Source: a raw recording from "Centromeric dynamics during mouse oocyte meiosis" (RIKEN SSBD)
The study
Confocal time-lapses of mouse oocytes in meiosis, on SUMO, PIAS ligases (SUMO ligases), Sgo2 and PP2A at centromeres, and on centromeric cohesion.

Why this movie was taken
It is one of several recordings of oocytes expressing mNeonGreen-PIAS(dn)-Rec8f-CENP-C, a dominant-negative PIAS tethered to kinetochores through what is, by its name, a cleavable Rec8 fragment. A parallel set uses a version named non-cleavable (nc), presumably for comparison. Left panel: fluorescence, maximum projection of 10 planes 2.6 µm apart; green is mNeonGreen on the fusion, magenta is H2B-mCherry (chromosomes). Right panel: transmitted light, middle plane only. 0.119 µm per pixel, field 30 µm. 161 frames, about 5.86 min apart, 0 to 937.1 min; the meiotic stage at the start is not recorded. Whole-field jumps are probably microscope re-centring. Images are smoothed, gamma 0.8, with one fixed contrast per channel for this movie, so a weak channel can show mostly background. Bleaching is uncorrected, and the projection hides depth. The recording was not selected for its content and may be uneventful.

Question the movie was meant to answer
In an oocyte expressing this tethered fusion, how do the chromosomes behave over time, and is the green signal detectable on them, and if so when and where?

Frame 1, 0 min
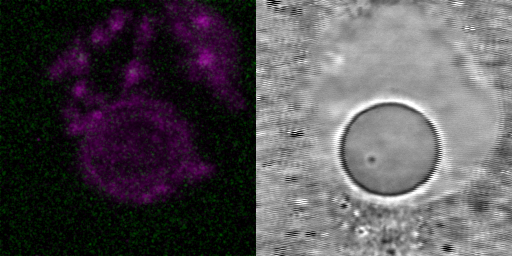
This mouse oocyte is still in prophase I arrest, with its germinal vesicle (nucleus) intact. In transmitted light the smooth nucleoplasm stands out from granular cytoplasm and encloses a compact nucleolus about 12 µm across. H2B-mCherry shows decondensed chromatin wrapping the nucleolus as a shell, with strands reaching into the nucleoplasm. This resembles the surrounded-nucleolus configuration, which in other work marks oocytes competent to resume meiosis, though so much outlying chromatin may mean the transition is incomplete. The brighter H2B foci are probably chromocentres, where pericentromeric heterochromatin clusters.

On resumption, the envelope should break down, bivalents condense and a spindle align them. In anaphase I, separase cleaves Rec8 along the arms to release homologues, while Sgo2-PP2A keeps centromeric Rec8 dephosphorylated and uncut, holding sister chromatids together until meiosis II. The fusion uses CENP-C to bring dominant-negative PIAS to kinetochores, presumably to block local SUMOylation; its Rec8 fragment should let separase cut the mNeonGreen-PIAS part free at anaphase I, if it is accessible there.

For now, mNeonGreen forms no distinct centromeric dots. Its faint diffuse signal is slightly weaker inside the nucleus than in the cytoplasm, so any fusion already made may be held outside the envelope, although cytoplasmic autofluorescence could give the same difference.

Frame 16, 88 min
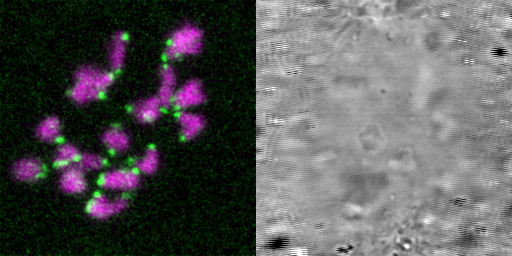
The oocyte has resumed meiosis and entered prometaphase I. At 23 min the transmitted-light plane still shows the nucleolus and nuclear boundary; by 29 min the nucleolus is gone from that plane, the boundary is blurred and the chromatin shell has collapsed into a solid mass, so envelope breakdown probably falls between those times. By 47 min chromatin has condensed into thick bodies, and by 88 min these have spread into mostly separate bivalents, some stretched. CDK1 activation probably drives the disassembly and condensin the compaction, while early spindle microtubules may separate the bivalents, though none are labelled here.

mNeonGreen fusion first forms clear foci at 35 min, within about 12 min of the probable breakdown, and they brighten until about 60-90 min. They start clustered, as expected if centromeres still share chromocentres, then disperse with the bivalents to their tips. Mouse centromeres are near-terminal, so this fits CENP-C-directed kinetochore targeting. The diffuse signal was lower in the nucleus than in the cytoplasm beforehand, so access after envelope breakdown is a good explanation for the sudden appearance; continuing translation or local concentration by condensation could contribute. No homologues have segregated, so Rec8-fragment cleavage remains untested.

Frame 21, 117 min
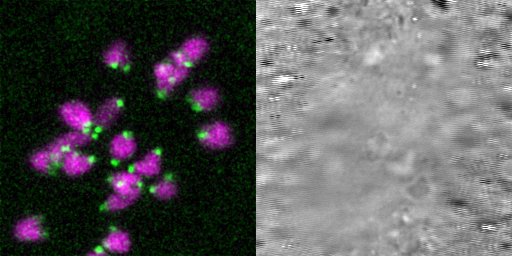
The oocyte remains in prometaphase I, with its bivalents still individualising and spreading outward. A bivalent clump separates at one edge between 94 and 111 min. Another releases a compact bivalent between 105 and 111 min, and by 117 min chromosomes reach the edge of the field. There is no plate or homologue segregation.

Several outlying bivalents now turn their mNeonGreen foci toward the middle of the group, with their arms outward. In other mouse oocyte studies, chromosomes adopt this arrangement around an early microtubule ball, where kinetochores interact with microtubules while motors such as chromokinesins push the arms out. That is probably happening here, but the orientation is not universal and no microtubules are labelled. Elongated bivalents have foci at their tips, whereas compact ones often show two on one side, perhaps reflecting chiasma position or viewing angle.

The fusion stays centromeric without an obvious change in strength, so these early movements proceed with it bound. Whether it alters them needs a control.

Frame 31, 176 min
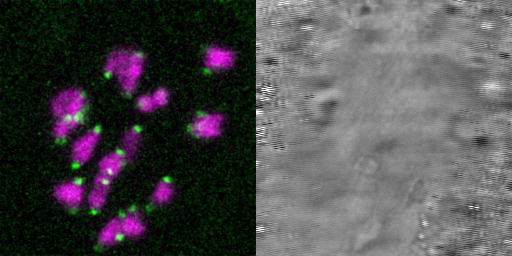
The oocyte stays in prometaphase I, and its bivalents are beginning to come under tension, though no plate has formed. By 135 min many bivalents border a chromosome-poor middle, and the inward-facing foci on those at one side persist. In other mouse oocyte studies, chromosomes form a belt around the growing spindle. That may be happening here, but the projection hides depth.

By 176 min several bivalents are elongated with mNeonGreen foci at opposite ends, some roughly parallel to one another. Homologous kinetochores are probably being pulled in opposite directions while arm cohesion holds the homologues together. These attachments look provisional: the bivalents keep rotating and regrouping, and others still have foci on one side.

The fusion remains at most centromeres. A small bilobed bivalent shows two foci at 164 min but none clearly at 176 min; depth or noise could explain this single loss. Without homologue segregation, it does not demonstrate separase cleavage.

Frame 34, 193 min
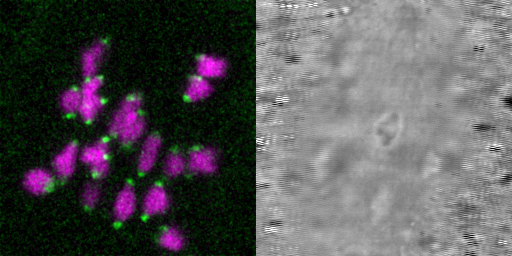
The oocyte is still in prometaphase I, but its bivalents are increasingly orienting along a shared axis. By 193 min several on one side of the group lie side by side, roughly parallel, with mNeonGreen foci at opposite ends. This is the geometry expected as homologous kinetochores engage opposite spindle poles, with chiasmata and arm cohesion resisting the pull. The spindle is probably becoming bipolar, although no microtubules are labelled and the foci show orientation, not attachment or tension.

Alignment is incomplete. The chain of end-to-end bivalents in the middle breaks up and regroups between 182 and 193 min, and some chromosomes remain outlying. Such rapid rearrangement suggests that attachments are still being made and lost.

The small bilobed bivalent again shows a focus on each lobe at 182 min, so its missing signal at 176 min was temporary, probably from depth or noise. The fusion thus remains centromeric, with no sign of its release or of homologue separation.

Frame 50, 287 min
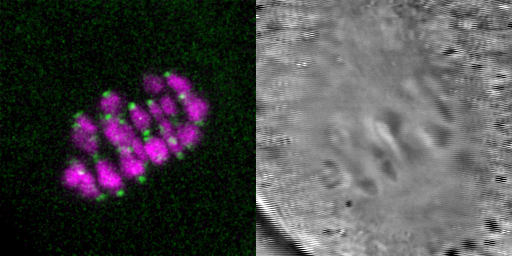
The oocyte has moved from scattered prometaphase I toward metaphase I, gathering its bivalents into a common band. Many align side by side by 223 min, and by 258 min most form a band with their long axes across it and mNeonGreen foci facing opposite sides. This fits a bipolar spindle pulling homologous kinetochores apart while chromosome-arm cohesion resists. Congression is not steady: the band loosens and a bivalent lies outside it at 269 min, then the group is compact again at 287 min. Attachments are probably still being corrected, so this is not yet a stable plate.

At 223 and 240 min, two small chromatin lobes lie end to end with foci at their outer ends and little chromatin between. They are probably one bivalent stretched around a terminal chiasma, though separated homologues cannot be excluded.

The fusion remains centromeric, with no coordinated homologue segregation. The probable oocyte edge has entered the field, but re-centring prevents inferring spindle migration.

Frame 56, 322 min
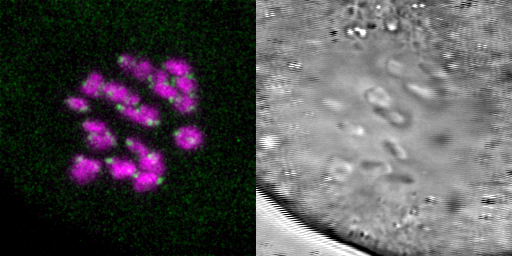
The oocyte's compact band opens, either because congression is partly reversed or because the spindle is starting to tip toward the viewer. A cleft divides the group at 293 min, partly closes by 305 min, then wider gaps leave a looser array by 316-322 min. The band broadens from about 9 to 14 µm while its long dimension stays near 17 µm. One compact bivalent is isolated from 310 min onward, with a small chromatin body outlying on the opposite side.

This is not anaphase: the gaps run mostly between bivalents and along their long axes, with no two sets of homologues moving apart. Many bivalents keep a roughly shared orientation, so the spindle axis persists. More of them are now sharp in the single transmitted-light plane than before the band opened, which favours a tilting belt; kinetochore-microtubule error correction, with attachments released and remade, could also contribute.

mNeonGreen fusion remains at many centromeres, though several foci look fainter by 322 min. Depth, orientation or bleaching could cause that, so it is not evidence of separase cleavage. Without a control, the opening of the band cannot be attributed to the fusion.

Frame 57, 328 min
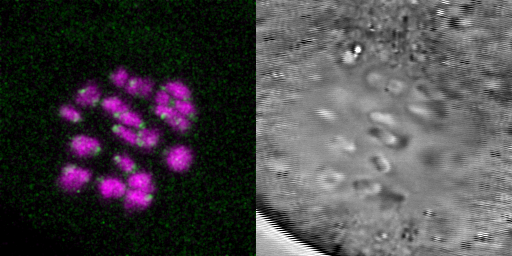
The oocyte's bivalents remain in an open but still partly ordered array, shifting locally without any segregation. The slender bivalent that touched a compact neighbour at 322 min is now separate, with mNeonGreen foci at both ends, so homologous kinetochores probably face opposite poles while arm cohesion still joins them. Central bivalents keep a similar shared tilt. In the cluster at one edge, however, several bivalents surround a small gap containing a faint focus, so orientation still varies.

In transmitted light, a smooth, granule-poor zone surrounds the chromosomes and extends beyond them on one side. Spindles exclude organelles in other mouse oocytes, so this probably marks the spindle region and supports the idea that a spindle persists while chromosomes reposition or the whole structure tilts.

The fusion remains at many centromeres, but the isolated round bivalent has lost its distinct edge focus. Rotation, depth or noise could explain this; without homologue segregation, it does not indicate separase cleavage.

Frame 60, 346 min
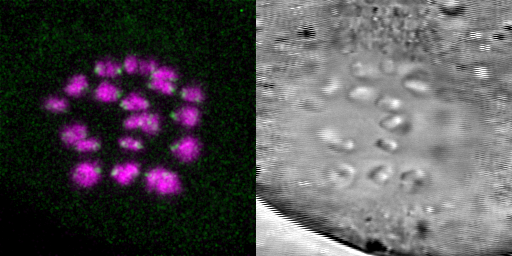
The oocyte's bivalents separate from one another within an array that hardly grows, so this looks more like a plate coming into face-on view than renewed scattering. The cluster at one edge opens by 334 min, and by 346 min its members have spread along an arc, leaving an outer ring around a central column, while the whole array stays about 15 by 17 µm. More bivalents also come into sharp view in the single transmitted-light plane. About 20 chromatin bodies can be distinguished, though some overlap. That fits the mouse's 20 bivalents and argues against widespread homologue separation.

The central bivalents also turn in the same direction: the slender one rotates from strongly tilted to nearly level, with mNeonGreen foci still at both ends. Such shared turning probably reflects rotation of the spindle axis. Several outer bivalents on opposite sides have foci facing inward; their homologues may not yet be stably bioriented, or the projection may hide a second focus.

The isolated round bivalent regains foci at 334 min and keeps one facing inward, so their loss at 328 min was temporary. The fusion remains centromeric, with no evidence of separase release.

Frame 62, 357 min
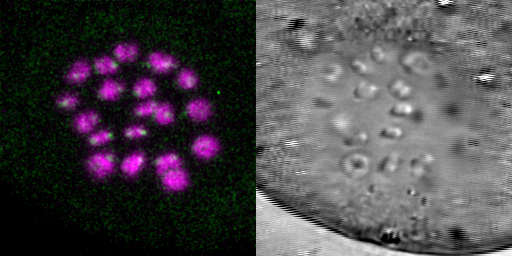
The oocyte's bivalents are now individually spaced, and the array probably looks open largely because the spindle has tipped toward the viewing axis. Overlapping pairs come apart by 351 min, leaving about 19-20 bodies at 357 min, arranged as an outer ring around a few central ones. Several look rounder, their median length falling from about 3.3 µm in the side-on band to 2.9 µm, with mNeonGreen foci over the chromatin rather than at two ends, as expected for bivalents seen nearly end-on. About a dozen are visible in the single transmitted-light plane, which also suggests a shallow layer. The plate may therefore be largely intact, though this needs a side view to settle.

The tilt is incomplete, because two slender bivalents still carry foci at opposite ends and swing together by 351 min, consistent with a shared spindle axis.

The inward foci on two outer bivalents weaken by 357 min, which rotation or depth could explain. The near-constant count argues against homologue separation, and the fusion remains visible at many other centromeres.

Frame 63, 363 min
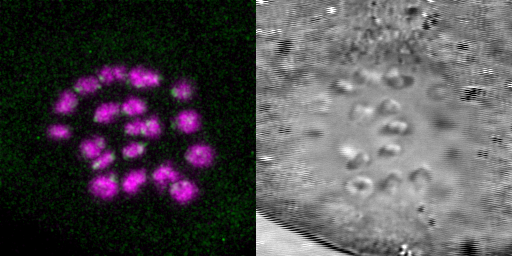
The oocyte's bivalents turn together as one linked array, which suggests that a shared structure, probably the spindle, still holds them. Nearly all keep their neighbours while the group rotates by roughly 10° within the image plane. The two slender bivalents turn the same way, somewhat further, and keep mNeonGreen foci at both ends. Spindle rotation would explain this, but the whole oocyte may have turned.

Individual orientations also change. Several bivalents on the upper arc lengthen along it, and one now shows a focus at each end, so they are seen less end-on. The array may be tipping back slightly, or these bivalents may be turning or stretching between opposite poles.

An outer bivalent regains a strong inward focus, and its neighbour has a fainter one, so their weakening at 357 min was temporary. About 19 bodies remain, with the fusion still centromeric on many, giving no sign of homologue separation or separase release.

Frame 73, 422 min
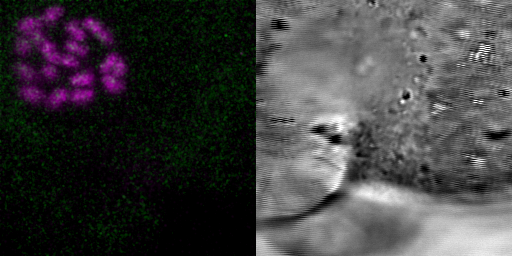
The oocyte enters anaphase I: between 410 and 416 min its homologues come apart. Until then the array stays undivided. Its central bivalents swing from nearly level at 363 min to nearly upright at 392 min, many with mNeonGreen foci toward opposite ends, probably because a spindle pointing close to the viewer shifts its projected axis, and the bivalents crowd together from about 398 min. At 416 min the roughly 20 bivalents are replaced by about 38 smaller bodies, about 3.3 µm² each instead of about 5.5, in two sets whose centres lie roughly 11 µm apart in projection. This is what separase should do once the anaphase-promoting complex frees it: cutting arm cohesion resolves chiasmata and turns bivalents into dyads (PMC8629431). The order of events and near-equal sets give no obvious sign of mass non-disjunction, but overlap prevents an exact count.

By 422 min only one set of about 19 bodies is clearly in view, as a dimmer ring beside a fold in the oocyte surface and a smooth rounded bulge. The bulge is probably the first polar body being extruded; which set is in view cannot be told.

The fusion's foci lose about a third of their contrast within the 6 min of anaphase onset, leaving a few at 416 min. H2B-mCherry dims too, and oocytes with the non-cleavable version also lose foci across anaphase I, so this loss alone does not show separase cutting the fusion.

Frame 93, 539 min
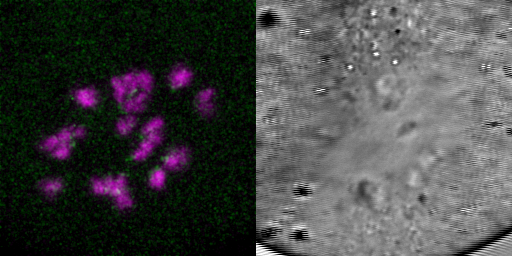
The oocyte finishes meiosis I and passes into prometaphase II. At 428-433 min a ring of chromosomes lies beside the deepening cleft at the surface and leaves the field, and chromosomes are out of view or focus from about 439 to 474 min, so the end of the division and the fate of the second set are not seen. From 480 to 498 min one set is a compact group about 10-11 by 6-7 µm, with brighter H2B-mCherry than before division, as expected when segregated chromosomes cluster without reforming an interphase nucleus. From 504 min it loosens, and by 539 min the chromosomes span about 21 µm around a smooth, oblique zone that probably marks the new spindle. In other mouse oocytes, about 40 min of anaphase-telophase and 40 min of interkinesis precede a prometaphase II in which chromosomes individualise and move apart before congressing (PMC6680117); the timing here matches.

At 521 min one body has a single focus and two diverging lobes, as expected of a dyad held at its centromeres, so centromeric cohesion survived at least there.

mNeonGreen foci are visible at 486-498 min around the hollow centre of the group, weaker than before division, so some fusion stays on centromeres after anaphase I. By 539 min they are fewer and fainter, which depth, noise, bleaching or further release could explain.

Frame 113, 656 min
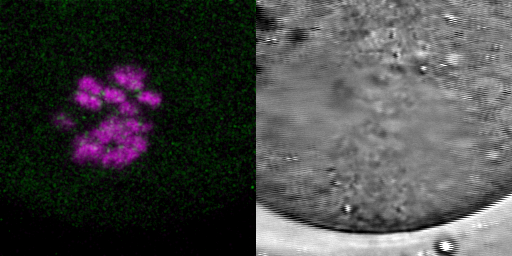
The oocyte, now in prometaphase II, rebuilds an ordered array of dyads and begins to congress them. From 580 to 615 min about 20 small bodies form a ring around a few central ones, and many visible in the single transmitted-light plane imply a shallow layer. Twenty is the number expected if one dyad from each bivalent stayed in the oocyte, and each body is clearly smaller than a bivalent was. Many carry one inward mNeonGreen focus, or share one between two lobes, instead of foci at opposite ends, as expected of dyads whose sister centromeres are still joined.

After 615 min the group tightens, and by 638 min smooth, organelle-poor zones flank it on both sides. Probably the spindle has tipped closer to the image plane while chromosomes congress. By 656 min a compact mass with a small hollow lies beside a looser cluster. These look too unequal, and too briefly separated, to be anaphase II, which in mouse oocytes normally waits for fertilisation.

Foci recover somewhat at 556-615 min, so part of the weakening at 539 min was temporary. They remain much weaker than in meiosis I. The fusion therefore escaped complete separase release at anaphase I or was replenished.

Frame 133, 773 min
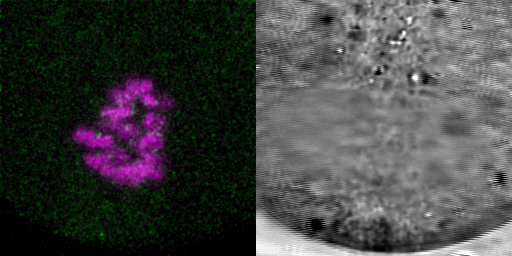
The oocyte has formed a metaphase II-like band in a side-lying spindle, though the band later loosens slightly. Between 674 and 715 min many chromosomes lie across it, roughly parallel. In transmitted light, the smooth organelle-poor zone extends to both sides of the chromosomes, parallel to the nearby oocyte edge, supporting the earlier inference that the spindle tipped into the image plane. A spindle parallel to the cortex is typical of metaphase II in other mouse oocytes. By 756-773 min the band broadens from about 7-8 to 9-10 µm and gaps open between chromosomes. Partial spindle tilt or weak congression could explain this; with no two sets moving apart, it is not anaphase II.

Some chromosomes carry mNeonGreen between two lobes, most clearly a protruding one at 674 min and another at 773 min, as expected of dyads joined at their centromeres. Elsewhere foci are too faint to place.

The fusion's foci are clearest at 715 min and fewer at 756 min, but those persisting at 773 min argue against complete release.

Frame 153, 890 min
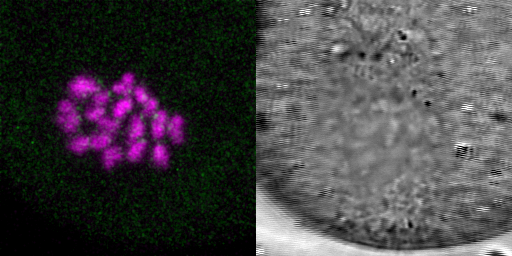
The oocyte's metaphase II spindle has probably swung back toward the viewing axis, opening the side-on band into a spread array without dividing. By 814 min the band has regained order, with elongated chromosomes lying parallel across it. From 832 to 849 min they become rounder and separate into about 20 bodies spanning about 15 µm, while the elongated smooth zone in transmitted light shrinks to a rounded patch. Foreshortening explains all this together, so the loosening at 773 min probably reflected tilt more than failed congression. From 849 to 890 min several chromosomes steepen and some overlap again.

At 791-814 min most detectable mNeonGreen foci lie inside the band, not at its outer edges, as expected of dyads with joined sister centromeres. Twenty dyads held in a stable array without segregation fit the arrest that mouse eggs maintain until fertilisation.

Faint foci persist to 890 min with little change in contrast since the first hours of meiosis II, so some fusion remains on centromeres; bleaching and any continuing translation prevent judging turnover.

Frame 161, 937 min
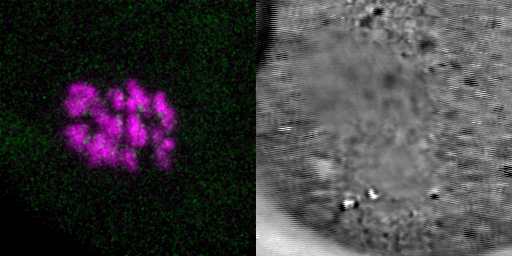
The oocyte ends the recording arrested in a metaphase II-like state, its spindle probably tipping partway back toward the image plane. From 908 min the smooth, organelle-poor zone in transmitted light lengthens to extend beyond the chromosomes on both sides, with faint streaks along it that may be spindle fibres. Meanwhile the array narrows from about 15 to 14 µm and its chromosomes overlap more. By 937 min those in one half stand roughly parallel to the zone's long axis, while the other half remains clumped and blurred, perhaps deeper. The gaps between chromosomes open and close without two sets moving apart, so sister chromatids have not separated.

Such a persistent spindle, more than 5 h after the dyads first re-formed an array, fits the metaphase II arrest that cytostatic factor maintains in unfertilised eggs. It also means sister centromeres have stayed together, so the tethered fusion did not cause visible loss of centromeric cohesion here.

mNeonGreen persists as sparse, weak foci on the chromosomes, one clear at 908 min, with no further decline by 937 min. The fusion was therefore strongly centromeric in meiosis I and still weakly so at the end, but how much separase removed cannot be separated from bleaching.

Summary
The oocyte begins in prophase I arrest (0 min), with chromatin around its nucleolus. Nuclear envelope breakdown probably falls between 23 and 29 min. By 88 min condensation has produced mostly separate bivalents. Through prometaphase I they spread, then increasingly point mNeonGreen foci in opposite directions (193 min), as expected when homologous kinetochores face opposite poles and arm cohesion resists. They gather into a band by 258-287 min, which opens into an array of about 20 bodies by 346-363 min, probably largely because the spindle tips toward the viewer.

Anaphase I begins between 410 and 416 min, about 6.5 h after envelope breakdown: some 38 smaller bodies appear in two sets about 11 µm apart. At 422 min one ring of about 19 lies beside a surface cleft and a bulge that is probably the first polar body. Chromosomes are then out of view or focus until about 474 min. One set returns as a compact group (480-498 min), scatters to about 21 µm in prometaphase II (539 min), and rebuilds an array of about 20 dyads (580-615 min). A metaphase II-like band forms by 674-715 min and opens and narrows with apparent spindle tilt, undivided to 937 min.

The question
The movie answers much of it. Chromosomes condense, individualise, orient, complete anaphase I and re-form a meiosis II array that persists, so in this oocyte the fusion blocked neither homologue separation nor visible sister cohesion. Subtler effects need controls without the fusion. Outcome varies: another oocyte with the cleavable fusion divided at about the same time, and one was still undivided at 937 min. mNeonGreen is detectable on chromosomes. It is absent from them at 0 min, forms clear foci from 35 min, and marks bivalent tips at 193 min and many centromeres at 346 min, fading gradually. Foci lose about a third of their contrast as anaphase I begins. Weak foci then persist through meiosis II, with small fluctuations, to 937 min. Separase release could explain the drop, but H2B-mCherry also dims, bleaching is uncorrected, and oocytes with the non-cleavable fusion lose foci across anaphase I too. Cleavage is therefore neither shown nor excluded.

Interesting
1. mNeonGreen foci weaken around anaphase I (410-422 min) yet remain detectable in meiosis II. Partial separase cleavage, protection of fragments near kinetochores, fresh fusion, or loss of CENP-C-bound protein could explain this. High confidence in anaphase, low in cleavage: the non-cleavable oocytes fall as well. Bleach-corrected, three-dimensional focus intensities in many oocytes, normalised to a second kinetochore marker, would test it.

2. mNeonGreen foci shift from opposite ends of bivalents (193-404 min) to inside the smaller bodies (580-937 min). This fits homologous kinetochores pulled apart in meiosis I, then dyads whose sister centromeres stay joined. Fairly high confidence for the group, lower for single chromosomes because the signal is weak. Chromosome spreads would count dyads and detect separated sisters.

3. mNeonGreen foci appear within about 12 min of probable envelope breakdown, and the diffuse signal is weaker in the nucleus than in the cytoplasm beforehand. The envelope may keep the fusion from centromeres, though autofluorescence and continuing translation are alternatives. The timing is secure; the cause is not. Holding oocytes in prophase I while expression continues, with total mNeonGreen measured, would test whether breakdown is required.

